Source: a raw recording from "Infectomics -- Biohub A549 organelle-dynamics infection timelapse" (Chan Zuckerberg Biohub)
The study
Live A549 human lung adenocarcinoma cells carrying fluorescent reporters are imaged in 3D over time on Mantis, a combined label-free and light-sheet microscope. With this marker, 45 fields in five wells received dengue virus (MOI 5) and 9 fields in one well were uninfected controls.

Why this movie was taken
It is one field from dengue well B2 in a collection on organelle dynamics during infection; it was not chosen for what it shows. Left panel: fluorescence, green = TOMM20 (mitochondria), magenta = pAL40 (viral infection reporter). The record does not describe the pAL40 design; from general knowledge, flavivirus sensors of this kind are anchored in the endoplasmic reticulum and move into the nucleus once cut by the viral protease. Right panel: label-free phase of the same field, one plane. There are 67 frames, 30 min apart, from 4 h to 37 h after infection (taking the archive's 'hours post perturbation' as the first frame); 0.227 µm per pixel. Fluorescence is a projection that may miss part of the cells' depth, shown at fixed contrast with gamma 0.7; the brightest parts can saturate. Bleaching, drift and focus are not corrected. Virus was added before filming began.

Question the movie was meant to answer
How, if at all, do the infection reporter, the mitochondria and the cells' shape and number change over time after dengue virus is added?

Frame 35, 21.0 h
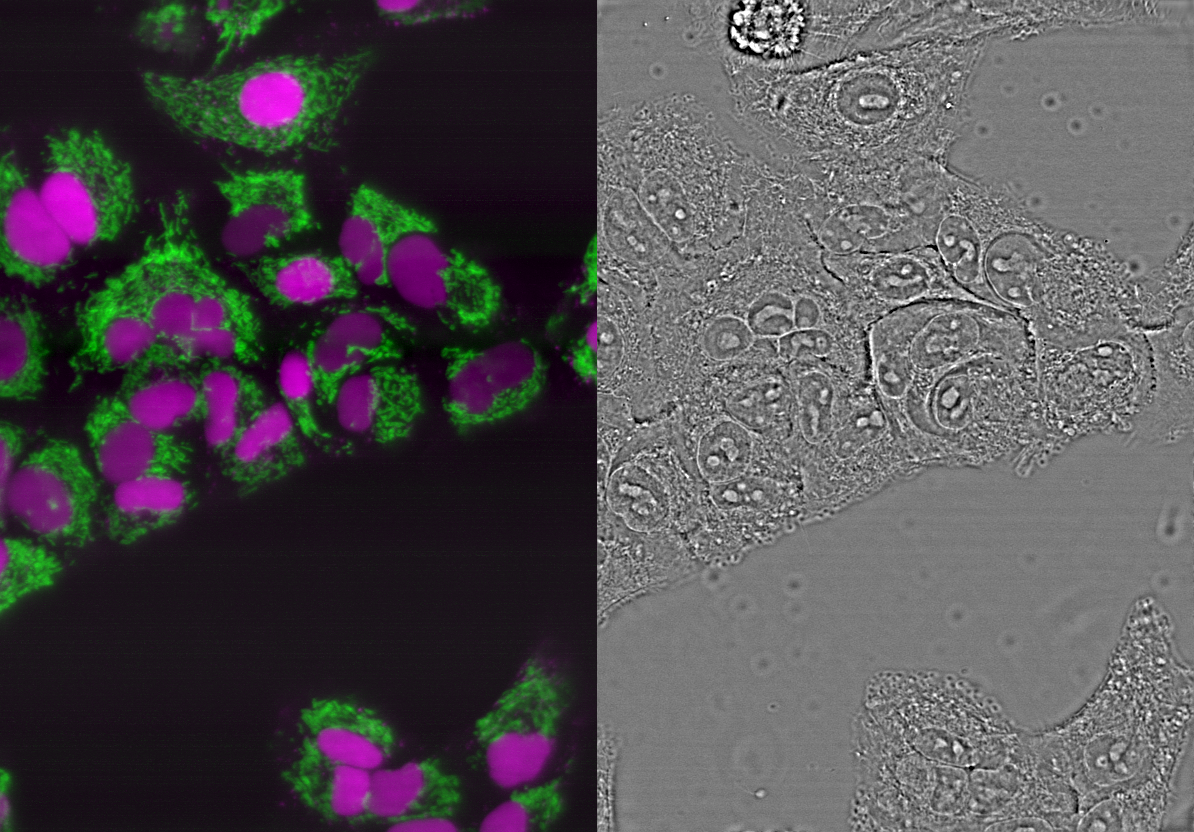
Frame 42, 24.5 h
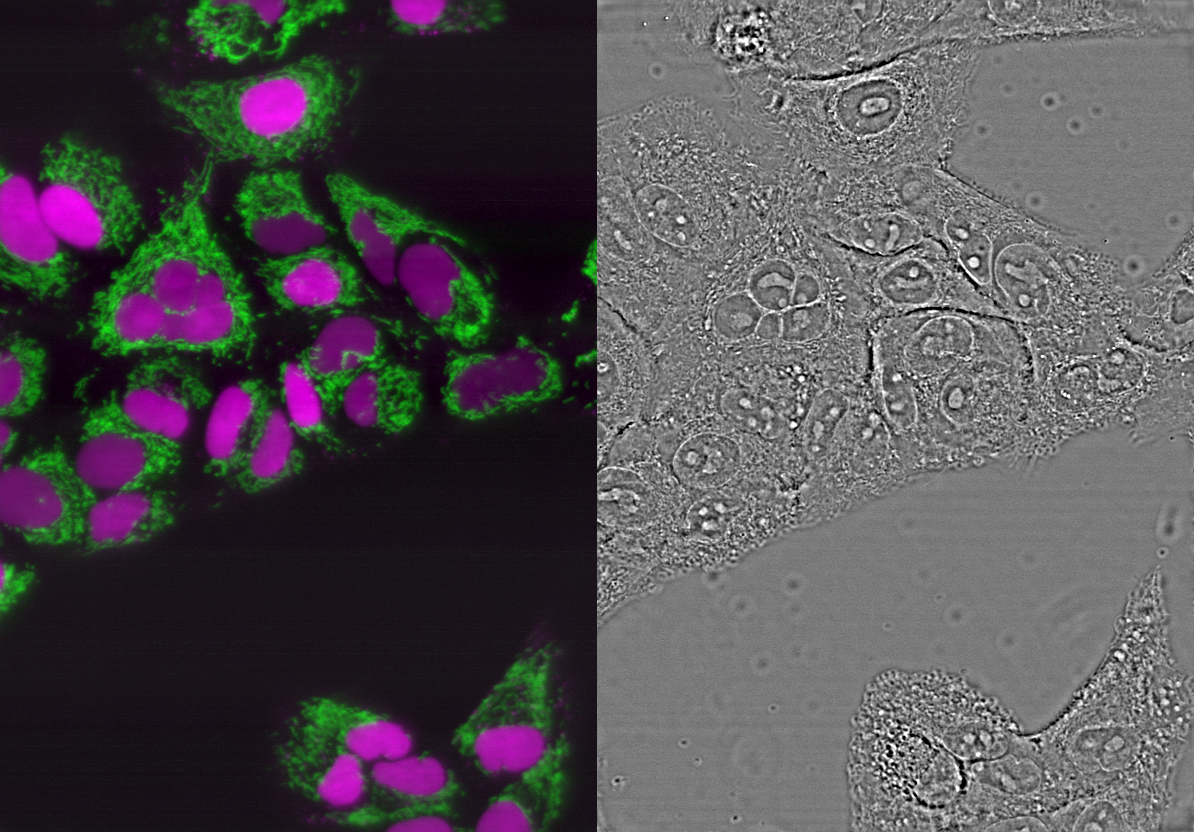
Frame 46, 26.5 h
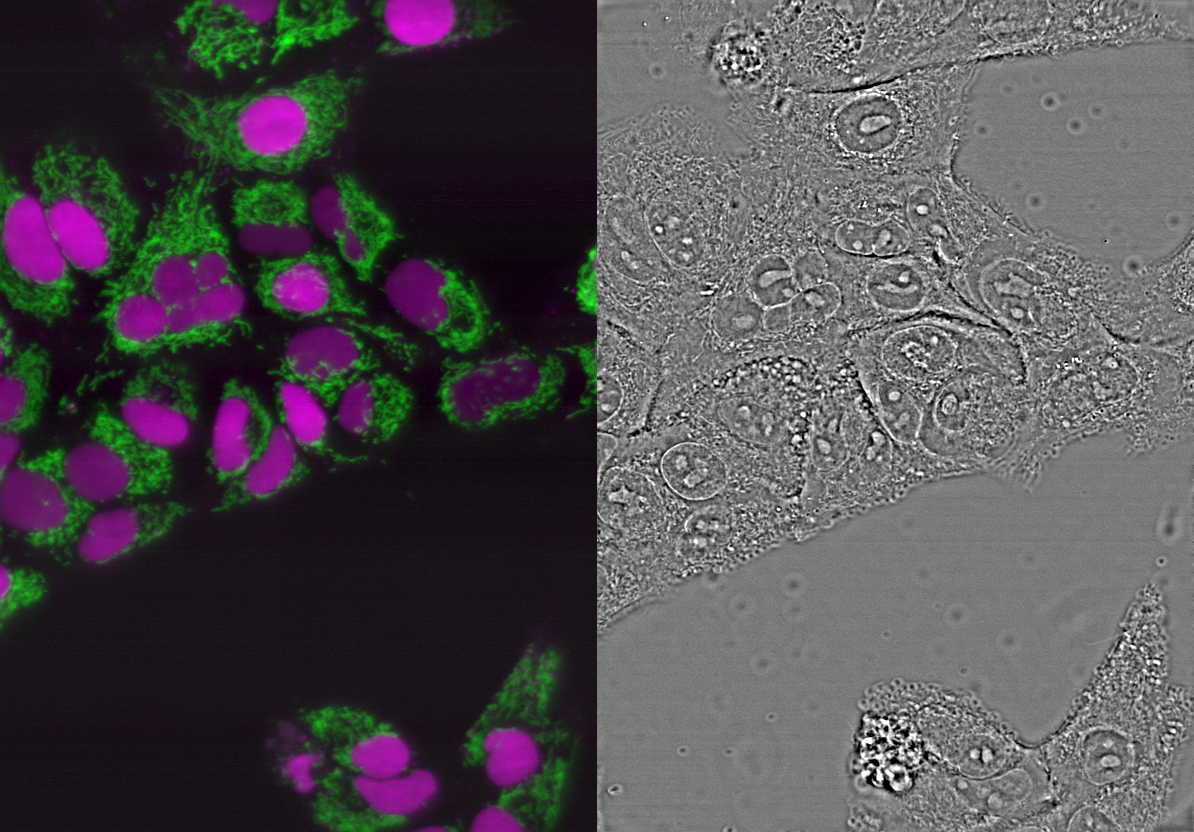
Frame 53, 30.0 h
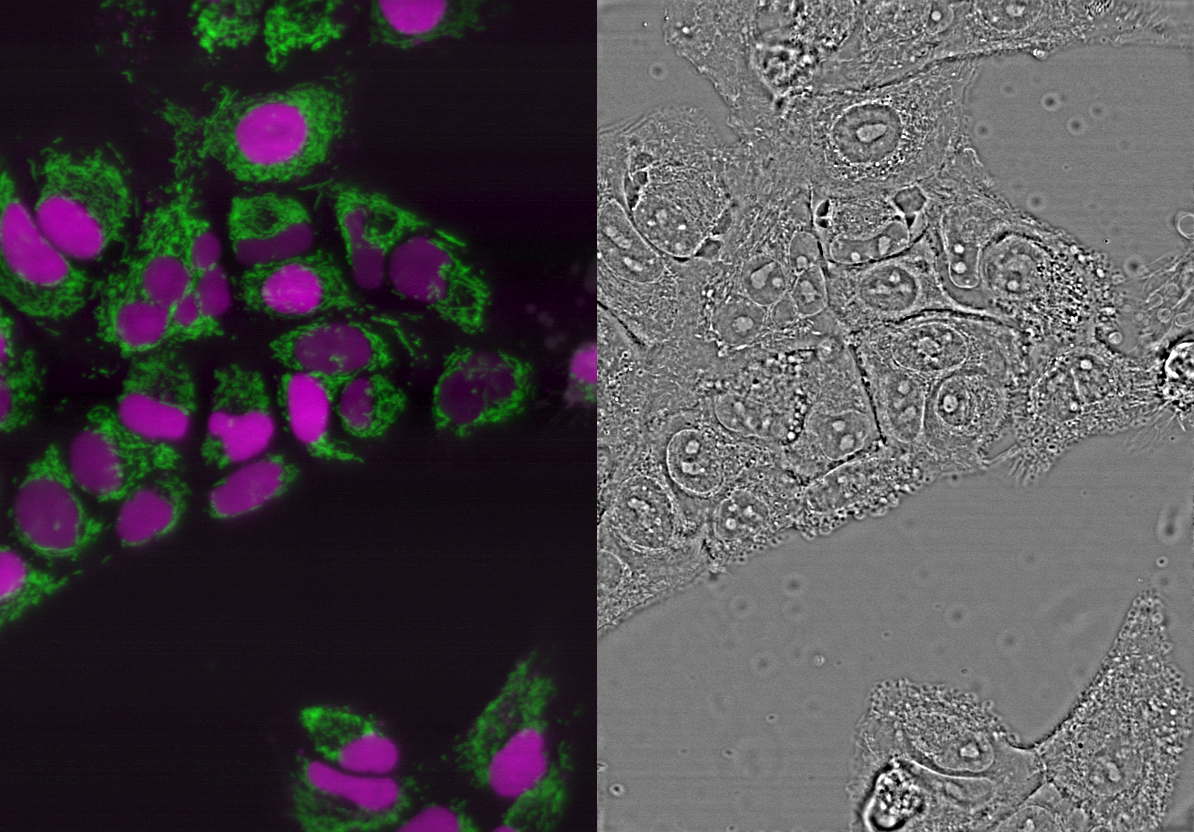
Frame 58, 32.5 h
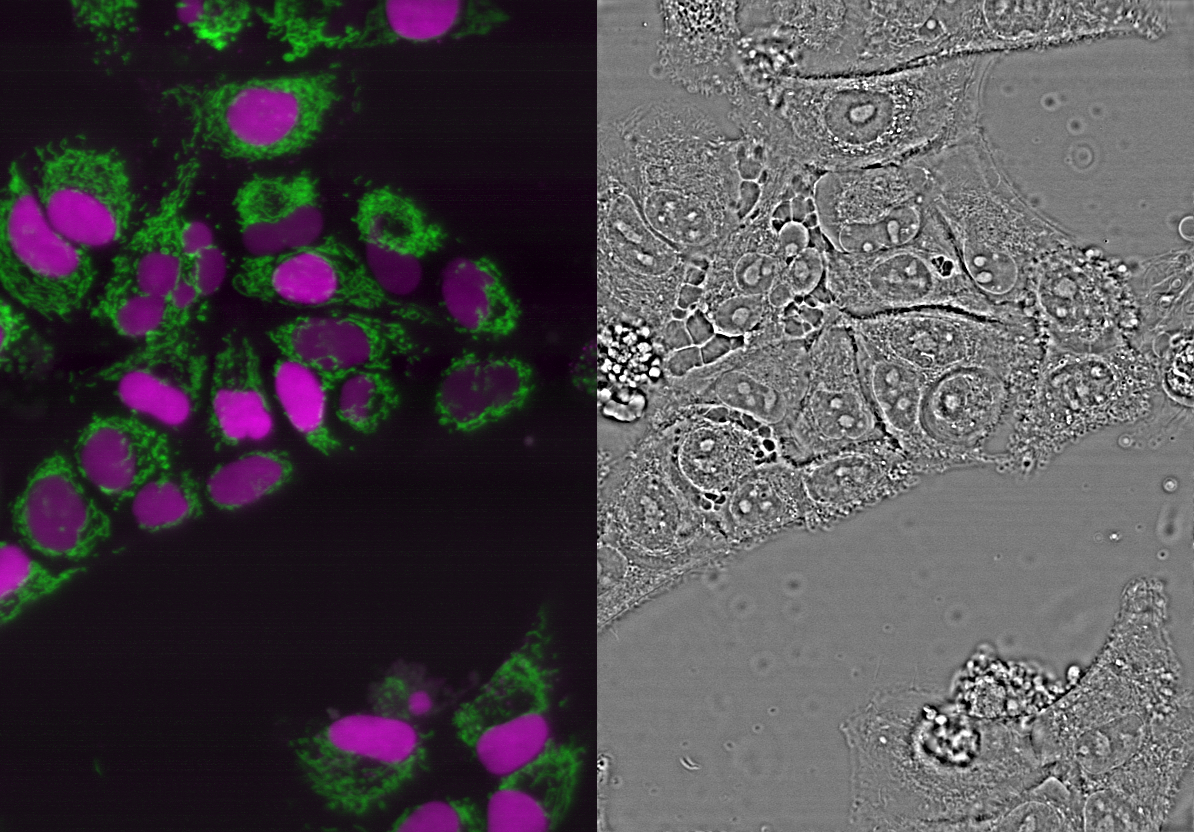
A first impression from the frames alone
Nuclear pAL40 reverses rank: the earliest, brightest nuclei fade while later responders hold or gain. Seen: at about 20.5 h the strongest responder is saturated and the left-hand pair is very bright, while the triangular cell is weaker. By 35-37 h the strongest responder and the pair have clearly faded, but the triangular and narrow cells' nuclei are as bright or brighter than before and now match or exceed the early responders. Uniform bleaching lowers all nuclei by the same fraction and cannot reverse their order, so the fading is probably cell-specific. Inference: in cells that activated first, reporter synthesis may have fallen below turnover (virus-driven or stress-driven shutdown of host synthesis), or the nuclei may have grown and diluted the reporter. The notes left bleaching as an equal explanation; this comparison weakens it.

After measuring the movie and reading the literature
Some dengue sensor nuclei fade, neighbours do not
Late in dengue infection 31 of 44 measured nuclei lost more than a fifth of their infection-sensor brightness while 13 nearly held or gained it, so the brightness order changed in places, but which cells faded was not explained by which lit up first or brightest.

The tests that would settle the cause, new synthesis, turnover and three-dimensional nuclear volume, cannot be run on these projections. The claim that the first cells to activate are the first to fade could be tested, and it came out negative.

The dengue sensor fills nuclei from about 8 h. I undid the display gamma, tracked nuclei backward and compared 22-24.5 h with 35-37 h. The crossing the first reader saw is real: the strongest responder keeps 0.44 of its signal, the triangular nucleus 0.84, its narrow sister 0.91, and a third nucleus gains to 1.16. Triangular over strongest climbs from 0.73 to 1.47. Measurement noise is about 2%, and no pair reverses between adjacent time windows.

The framing is weaker. The triangular nucleus loses less rather than gaining concentration, and filled about as early as the brighter pair nucleus. In this movie only 9 of 106 separable pairs reverse, and dim nuclei fade as steeply as the brightest.

Three further dengue wells show the same mixture. Of 44 nuclei, 13 keep at least 0.8, 19 keep at most 0.6, and only 4 hold or gain in both concentration and total signal. Early-filling nuclei hold in 5 of 20 cases, later ones in 8 of 24. One well, B3, does show a timing trend. In one B4 sister pair the slightly earlier nucleus gains and the other fades. The uninfected field has no filled nuclei, so it cannot show whether fading needs infection.

Shared brightness steps affect every field and may explain much of the average fall, but not differences between neighbours on one row. A weak left-right trend (rho -0.35, p=0.02) leaves room for some illumination effect. The projection may miss depth, so a change in nuclear thickness could produce part of the divergence; it persists in the 27 nuclei with stable outline.

The preferred account, a balance of supply and loss that tips at different times in different cells, is inferred. The strongest responder's puncta drain, and dengue represses host translation in A549 (PMC5225315). But neither the cytoplasmic pool nor TOMM20 predicts which cells hold, so shutdown of translation is not shown.

Nearest published work with this kind of sensor, PMC9640912, stops near 24 h with signal still rising. What is left as new is the divergence after that: a caution against ranking cells by late brightness.

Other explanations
1. Uniform bleaching, lamp or focus steps. Present: all four dengue fields drop together near frames 46-48 and 52-53, the control more weakly. Control reporter mean halves by frame 34, then is flat at 0.092-0.093. A common factor cannot make the crossings; sole cause of divergence about 3%. It may account for much of the average fall.

2. Uneven illumination. Same-row neighbours differ: narrow cell 0.91 beside a nucleus 13 µm away at 0.54; triangular 0.84 against 0.48-0.66 at similar y. Against dismissal: pooled retention falls with x (rho -0.35, p=0.02; B3 -0.62, p=0.04), so some contribution is possible. Main cause about 7%.

3. Nuclear height, or a projection missing depth. Core and integrated projected signal could both change if thickness leaves the projected range; z was not available. Area change is weakly related to retention (rho 0.29, p=0.06, holders tending to enlarge), so holders are not generally compacting in outline, but thickness is unknown. Main cause about 20%.

4. Leak from dying nuclei. Some cells die; the strongest responder keeps a smooth nucleus to 37 h. About 5%.

5. Division history. The triangular and narrow cells look like daughters of a mitosis near 6 h, the third holder of one near 16 h, but two daughters of the 13 h mitosis fade (0.59, 0.50). Not sufficient; not tested in the other wells.

6. Saturation, gamma or tracking noise. Excluded for the late window (odd/even rho 0.99, zero reversals between adjacent windows).

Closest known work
Nearest: PMC9640912 (FlavER; opened). Same: ER-anchored, protease-released NLS reporter in live dengue-infected cells, entry about 8 h, half-max about 14 h. Differs: U2OS, filming ends about 24 h, nuclear signal rises throughout; no late decline or rank change in the passages read. Left as new: only the divergence of nuclear signal between cells after about 24 h.

PMC12336820 (opened, passages): same reporter family, 20 h of imaging from 4 h, steady nuclear rise; no late fade in the passages read.

PMC5225315 (opened, passages): dengue represses host translation (progressive over 18-36 h in Huh7; also seen in A549; single-cell puromycin in Huh7). Supplies a possible mechanism; no live nuclear reporter.

PMC12279179 (not opened; abstract opening): host translation almost completely repressed in flavivirus-infected cells.

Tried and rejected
Automatic global linking fragmented tracks; replaced with backward seeded watershed tracking, checked on overlays.
Peak brightness as predictor: rho -0.06. Early half-max: 0.18, p=0.24; B3 alone positive. Cytoplasmic pool: -0.22, p=0.16. TOMM20 change: 0.04, p=0.79.
Dilution by nuclear spreading: rejected for the strongest responder; across cells area goes weakly the other way.
Core and integrated measures disagree for some: main-movie core/integrated rho 0.67; 2 of 13 holders by core fall below 0.8 by integral.
Excluded from correlations: saturated B3 nuclei, lobed, touching or border nuclei, and bottom-cluster nuclei whose identity was lost. Excluded saturated B3 nuclei look like holders but cannot be measured. Half-max times are approximate for cells dividing during filming and for tracks starting at frame 10. Cells that died before the end are not sampled.

